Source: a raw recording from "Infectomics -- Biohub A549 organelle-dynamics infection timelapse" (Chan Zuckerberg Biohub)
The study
Live A549 human lung adenocarcinoma cells carrying fluorescent reporters are imaged in 3D over time on Mantis, a correlative label-free and light-sheet microscope, under three conditions: uninfected (nothing added), dengue virus (MOI 5) and Zika virus (MOI 5). The collection pairs label-free and fluorescence images of cells during infection; 81 fields were filmed per condition.

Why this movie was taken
It is one field of the Zika well (B4), not chosen for what it shows. Left: fluorescence, green = CAAX-mScarlet (plasma membrane), magenta = H2B-IFP (nucleus). Right: label-free phase of the same field, one plane. No channel reports which cells are infected. 11 frames, 120 min apart, 5 to 25 h after infection (taking the archive's 'hours post perturbation' as the first frame); 0.260 µm per pixel. Fluorescence is a projection that may not span the cells' whole depth, shown at gamma 0.7 with fixed contrast; the brightest parts can saturate. Bleaching, drift and focus are uncorrected. Two-hour gaps can hide fast events and make cells hard to follow. Fields of one well may overlap, so they are not independent replicates.

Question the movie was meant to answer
Do cell shape, plasma membrane, nuclei and cell number change between 5 and 25 h after Zika virus is added, and how does this compare with the uninfected and dengue wells?

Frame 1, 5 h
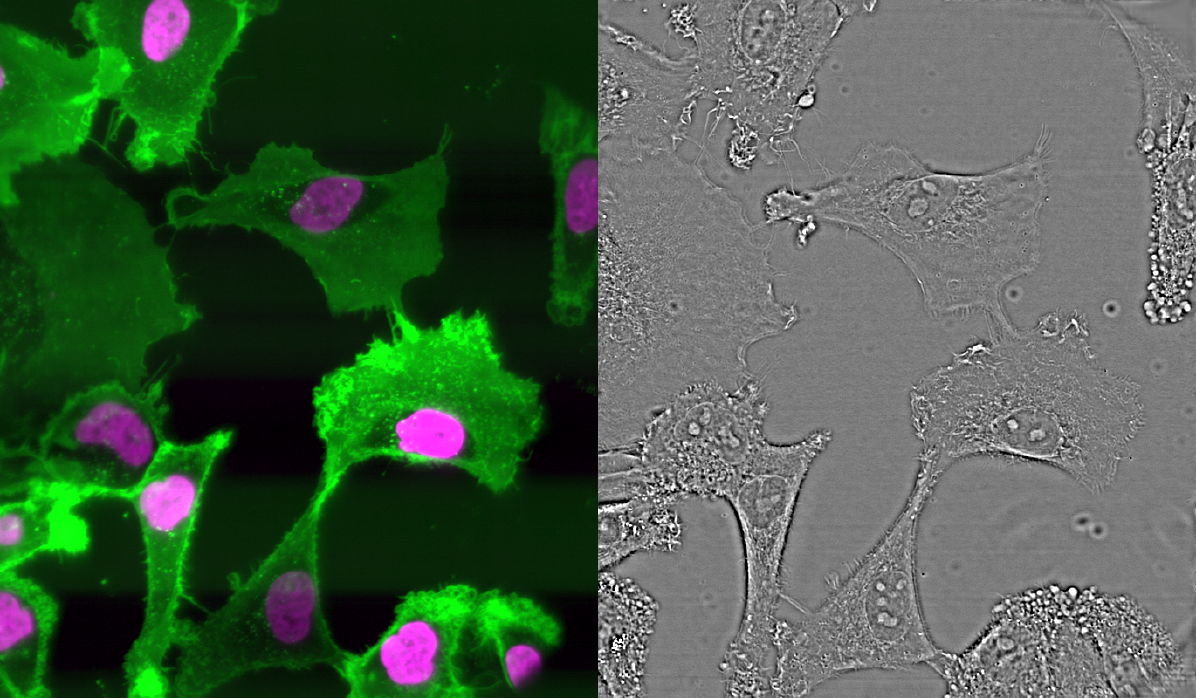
These are A549 lung adenocarcinoma cells, migratory epithelial cells growing sparsely enough to crawl, spread and touch only some neighbours. CAAX-mScarlet carries a lipid anchor that holds it on the inner face of the plasma membrane, so it traces edges, ruffles and some internal membranes; H2B-IFP sits in chromatin and reports nuclear shape, mitosis or condensation. Zika virus is known to enter by endocytosis and copy its RNA on remodelled ER in the cytoplasm, which neither marker labels directly. The movie therefore tests for downstream effects on shape, adhesion, nuclei and survival.

At 5 h, probably early in the first replication cycle, the cells look mostly adherent and alive. The central cell is spread into a thin sheet with filopodia-like tips and a narrow tail, while its brighter neighbour has a ruffled margin; both suggest active actin remodelling. CAAX puncta near the central nucleus are probably endosomes or Golgi-derived carriers. The clearly seen nuclei are in interphase, with nucleoli in phase and no fragmented chromatin, although H2B is saturated in the brightest ones. Two nuclei are already irregular: a dim one at lower left is bent like a kidney, and the ruffled cell's carries a small bud at its left end, perhaps a nuclear bleb or a micronucleus. Reporter brightness differs widely between cells, most simply through expression level. Cells at the right and lower edges already carry granular, bleb-like or vesicular surfaces, but without an infection marker these cannot be attributed to Zika.

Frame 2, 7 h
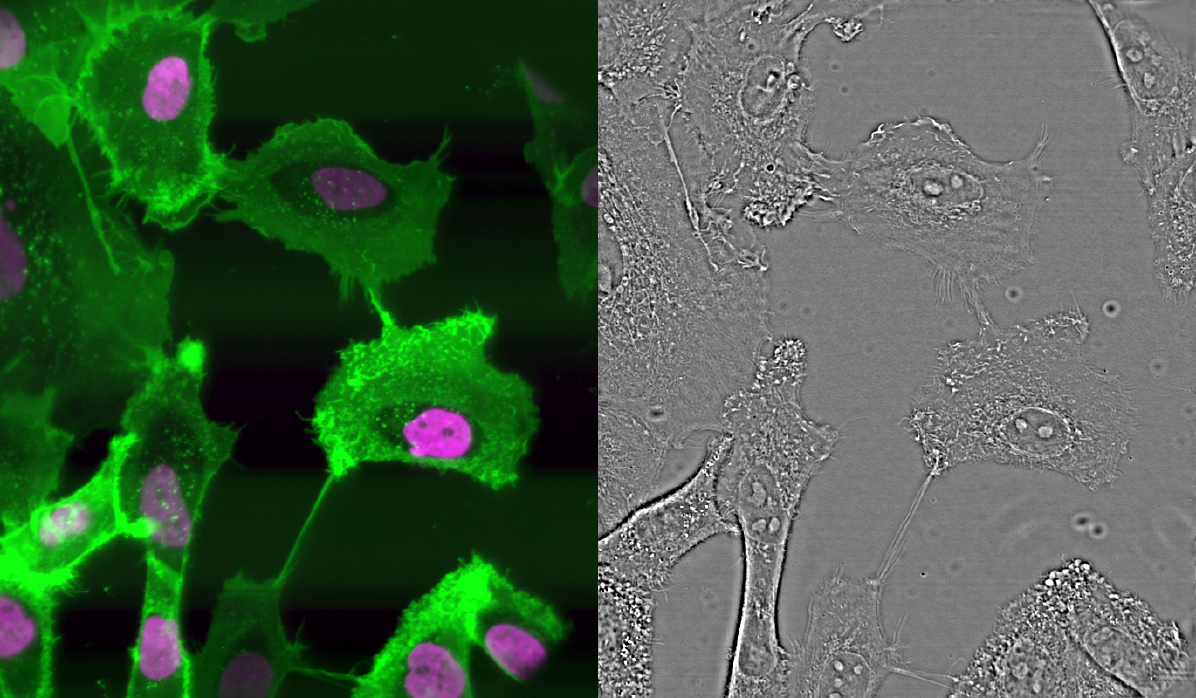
The cells are migrating and pulling on one another, with no sign of general collapse at 7 h. The lower cell has crawled away from the bright ruffled cell, and their broad connection has thinned to a taut membrane thread. It is probably a tether or retraction fibre left where adhesion outlasted the cell body's movement. The central cell has drawn in its narrow tail, rounded its outline and formed ruffles on its upper margin, while the cell above now reaches its side. Rear contraction and new actin-driven protrusion would explain this. At lower left, two cells slide along each other and a strongly CAAX-labelled neighbour pushes in against them.

The clearly visible nuclei remain in interphase, without condensation or fragmentation. CAAX puncta over one nucleus probably lie above or below it, superimposed by projection. The right-edge cell has lost its vesicle-studded tip from view, and the granular lower-right cells retain intact nuclei, so neither appearance establishes death. These behaviours are common in uninfected A549 cells and cannot be assigned to Zika.

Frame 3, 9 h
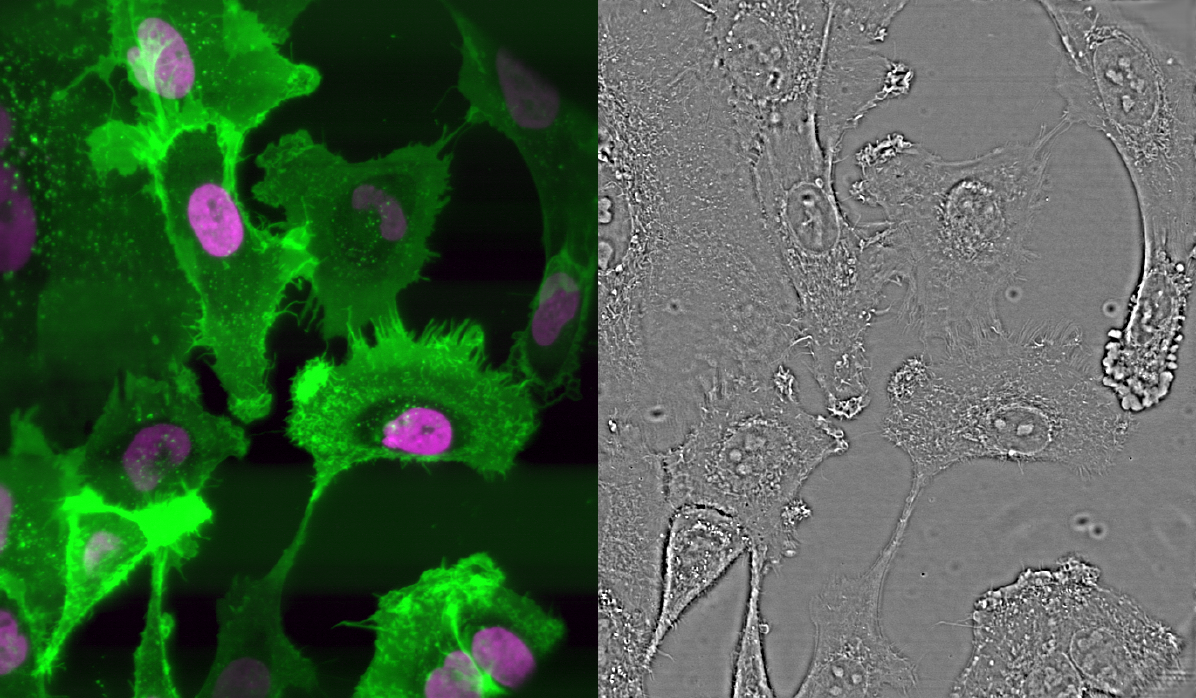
The cells are exchanging contacts and moving into open space. The upper cell has probably advanced toward the centre, carrying its nucleus with it and extending a long tongue with a ruffled tip, while another cell takes its former place. The taut thread below the ruffled cell has thickened into a tapered process, so it is a persistent, reinforced connection, not simply the passive remnant suggested at 7 h. The ruffled cell now sends finger-like projections toward the central cell.

The most notable change is in two dim nuclei, in the central and lower-left cells: oval at 7 h, they now look kidney-shaped, with CAAX puncta in or near the hollow. The lower-left nucleus was bent in the same way at 5 h, so this is a shape it can leave and re-enter within two hours. Endosomes or Golgi around the centrosome could indent them. Zika replication vesicles also gather on one side of the nucleus in A549 cells, but that was scored at 24 h (PMC13288479), and whether they would dent the nucleus here is a guess; uninfected A549 nuclei in this experiment also become notched. The right-edge cell ends in large bleb-like protrusions, yet its nucleus is not condensed. Zika-driven death is not evident.

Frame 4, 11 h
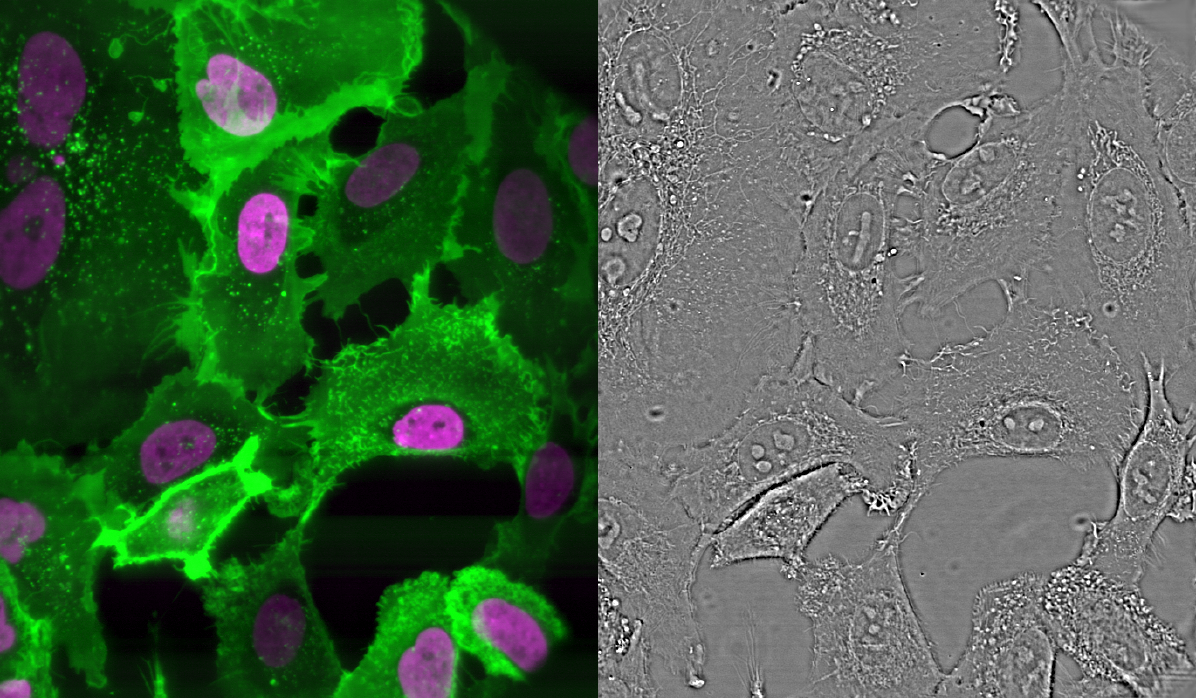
The cells are closing ranks. Their lamellae have spread into the space around the centre, leaving small holes bridged by thin membrane strands and interlocking fingers, as when A549 cells build new contacts. The ruffled cell has flattened its fringe of projections into a broad sheet toward these neighbours, with short microvillus-like ridges on its surface. The cell below has moved up, shortening their link; its concave free edge suggests contractile tension.

Both kidney-shaped nuclei are smooth ovals again, so that indentation was reversible. This weakens the case for stable Zika remodelling there, though the cells could still be infected. The blebbing right-edge cell has probably crawled downward and re-spread, its nucleus intact, which argues against death. At left, a large flat cell, possibly binucleate, carries small H2B bodies between two nuclei, perhaps micronuclei or engulfed chromatin. Chromatin elsewhere remains uncondensed, and none of this identifies infection.

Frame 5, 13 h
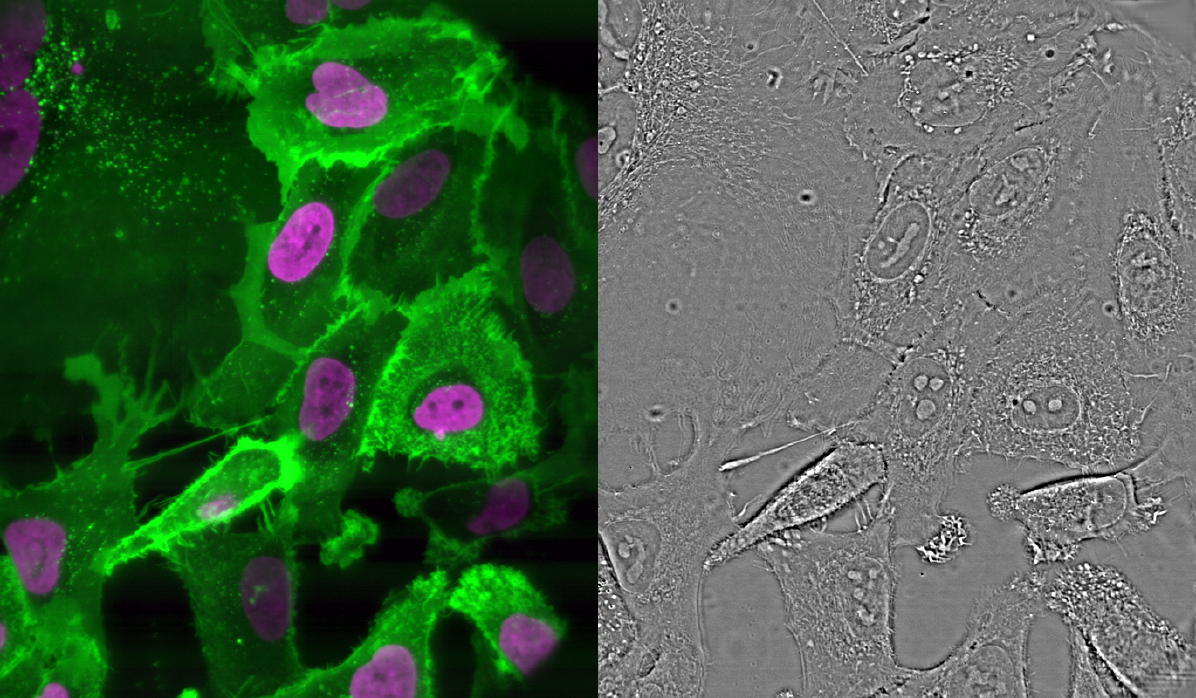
The cells have sealed the gaps around the centre: their sheets now meet along continuous borders, and the strongly CAAX-labelled bands there are probably overlapping or ruffled membranes. The cell that came down from above at 9 h now holds the centre, with the dim former central cell beside it. The cell formerly at lower left has apparently crawled about 40 µm in two hours to lie between this new central cell and the ruffled cell, carrying its nucleus along; a straight thread trailing behind it is probably a retraction fibre. The ruffled cell has pulled in to a compact fan and its link to the cell below is no longer visible, so that reinforced connection also proved temporary. The strongly CAAX-edged neighbour has stretched into a spindle.

The bud on the ruffled cell's nucleus, at its lower-left end since 5 h, now sits on its lower rim although the nucleoli have kept their places. It has therefore probably slid along the nucleus, which a separate micronucleus could do more easily than a fixed bleb. At right, what is probably the formerly re-spread cell has contracted, with bleb-like clusters at its ends. Its nucleus is angular but not condensed or fragmented, so motility and stress remain alternatives to Zika-driven death.

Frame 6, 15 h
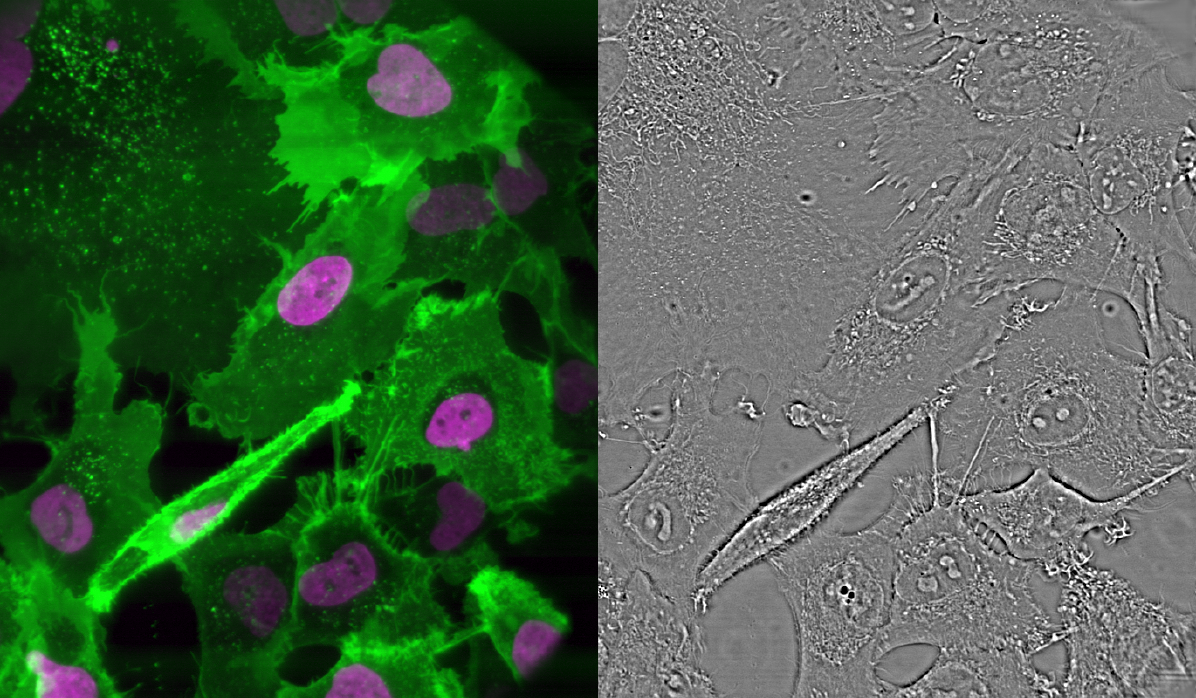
The cells are reopening the contacts they made by 13 h, so that seal was temporary. The cell wedged between the central and ruffled cells has probably backed out downward, carrying its two-nucleolus nucleus with it. Its upper margin is drawn into a fringe of fine fibres, with longer strands reaching the ruffled cell and the spindle's tip. These are probably retraction fibres, held by lingering adhesions as actomyosin pulls the cell body away.

The strongly CAAX-edged cell has stretched much further, its tip now ending where the central and ruffled cells meet. Front protrusion with a rear still attached would explain this. The ruffled cell has flattened, its surface projections sparser. The bud on its nucleus persists and has moved on along the lower rim toward the right, again past nucleoli that stay in place.

The retreating cell's nucleus is now notched, as is that of the neighbour to its right, probably through mechanical strain or perinuclear organelles. No chromatin looks condensed or fragmented, so vigorous motility still explains more here than Zika-driven death.

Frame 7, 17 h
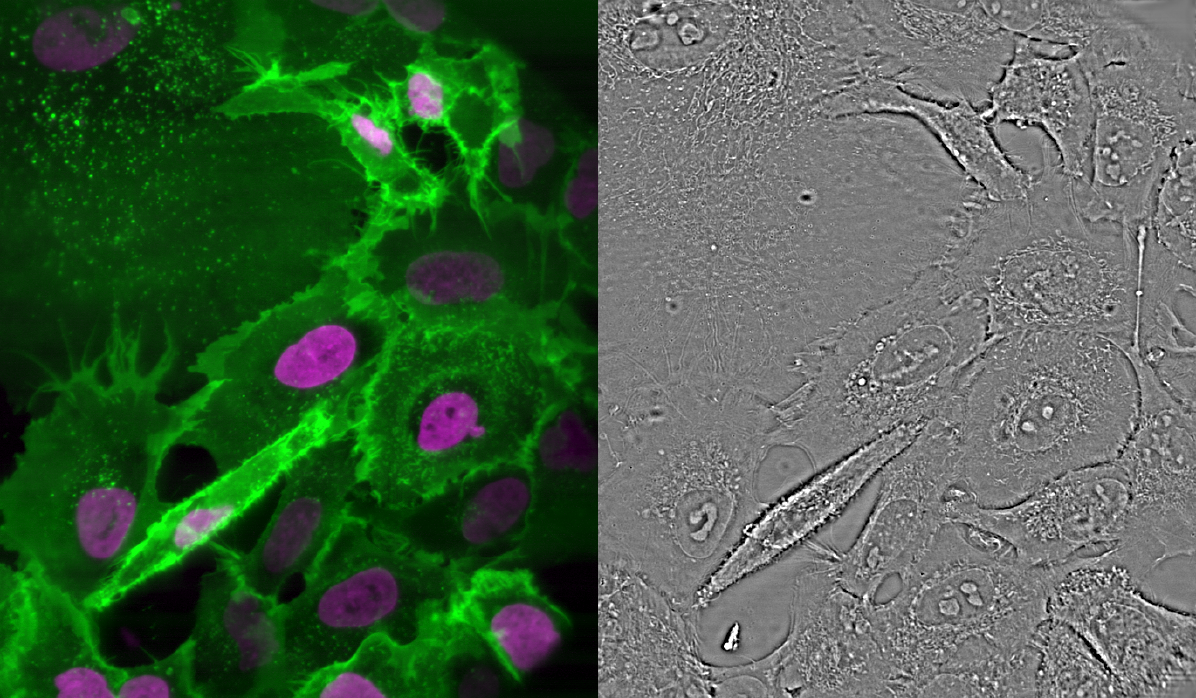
The upper cell has almost certainly divided since 15 h. Its single large nucleus and broad sheet are gone, replaced by two adjoining cells with small, dense, H2B-bright nuclei of about 84 and 110 µm², against 316 µm² before. Their still-compact chromatin suggests recent mitotic exit; rounding and anaphase fell within the two-hour gap. Both have strongly CAAX-labelled, fibre-fringed edges, as daughters re-spreading after mitosis would. Two small immigrants are possible but less likely. At least one cell here can therefore complete division in the Zika well, though its infection status is unknown.

The central cell and its dimmer neighbour have shifted downward and joined the ruffled cell along a continuous border. The ruffled cell has rounded into a disc and lost its long lower fibres, while the lower-left cell has widened its narrow process into a fingered lamella. The spindle has barely moved, but beside it two dim nuclei now lie where one lay at 15 h, one smooth and one lobed. Their combined H2B is about one and a half times that of the single nucleus, so a newcomer is likelier than a second division.

The ruffled cell's nuclear bud now protrudes sideways, having moved round the rim to the right. Both nuclei notched at 15 h are probably smooth again, favouring transient strain there.

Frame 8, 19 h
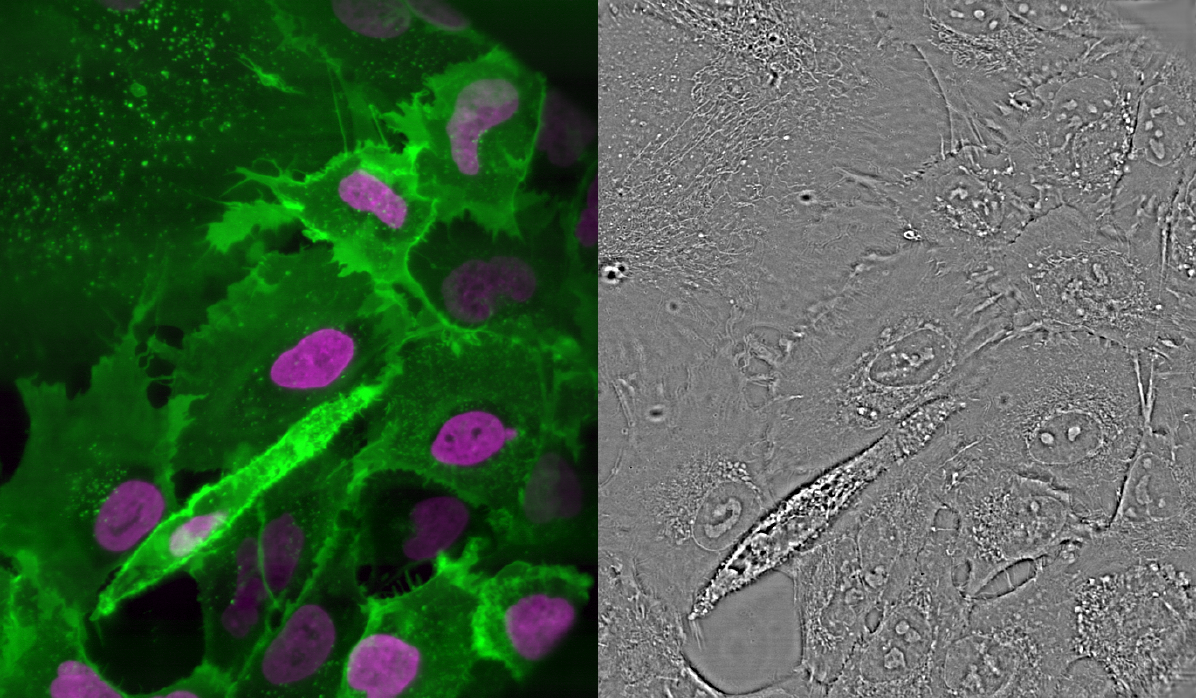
The two presumed daughters are settling into interphase, which strengthens the case for division before 17 h. Their nuclei have roughly doubled in outline, and their H2B signal has become less intense and more even, with nucleolus-like bodies in phase, as expected when chromatin decondenses and nuclei regrow in early G1. Both cells have exchanged their dense fibre fringes for broad, serrated lamellae and closed the hole between them, so adhesion and spreading are recovering too.

The right daughter's nucleus is strongly bent, with CAAX puncta along its hollow. Post-mitotic nuclei often re-form curved around the centrosome, so this needs no viral explanation. The dim neighbour below is the cell that lay at the centre early on, and its nucleus, kidney-shaped at 9 h and smooth by 11 h, is indented again. Crowding, perinuclear organelles or Zika replication membranes could each do this, but the earlier recovery favours something reversible. The lobed dim nucleus under the spindle has drawn out into a dumbbell, probably squeezed between its neighbours.

The ruffled cell has flattened, yet its nuclear bud persists. The spindle has extended its upper tip, while the lower-left cell has filled its fingered edge into a sheet. No nucleus looks pyknotic or fragmented.

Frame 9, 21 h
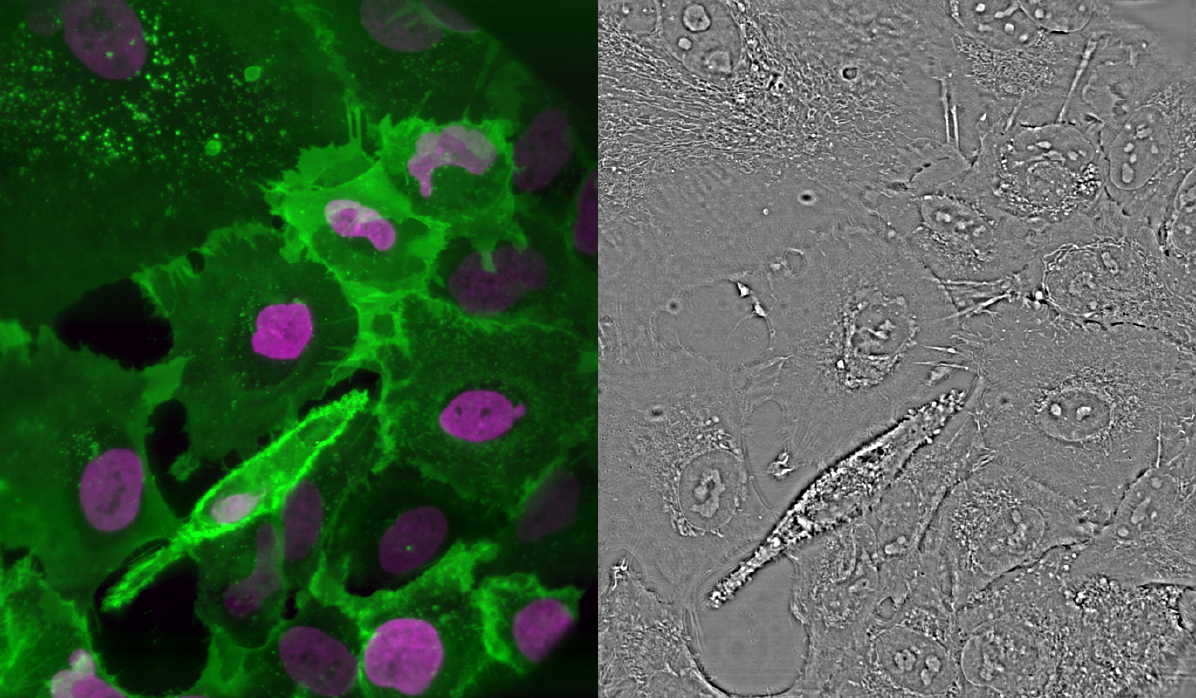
The cells around the centre are pulling apart again, so the continuous sheet there is still being remodelled. The central cell has withdrawn from its left-hand neighbour and from the spindle, opening gaps at its margins with a small membrane remnant in one, probably left by lingering adhesion. Its smooth oval nucleus has become angular and creased, and its outline has shrunk by about a fifth, to roughly 206 µm². The H2B signal has not brightened as it would if chromatin were condensing, so mitotic entry has little support. Loss of stretch as the cell contracts could let the nucleus round up or tilt and its envelope fold.

The spindle has freed its upper tip, while its nucleus has advanced about 12 µm toward that end and its rear has thinned, as expected when actomyosin drives the cell body forward.

The daughters have drawn closer, and the left one now joins the central and ruffled cells through a bridging membrane lattice. Both daughters' nuclei remain deformed, so slow post-mitotic rounding cannot be separated from crowding or viral effects. The dim neighbour's notch persists, with CAAX membrane in it, but another dim nucleus below has smoothed. The nuclear bud remains, and no fully visible nucleus looks pyknotic.

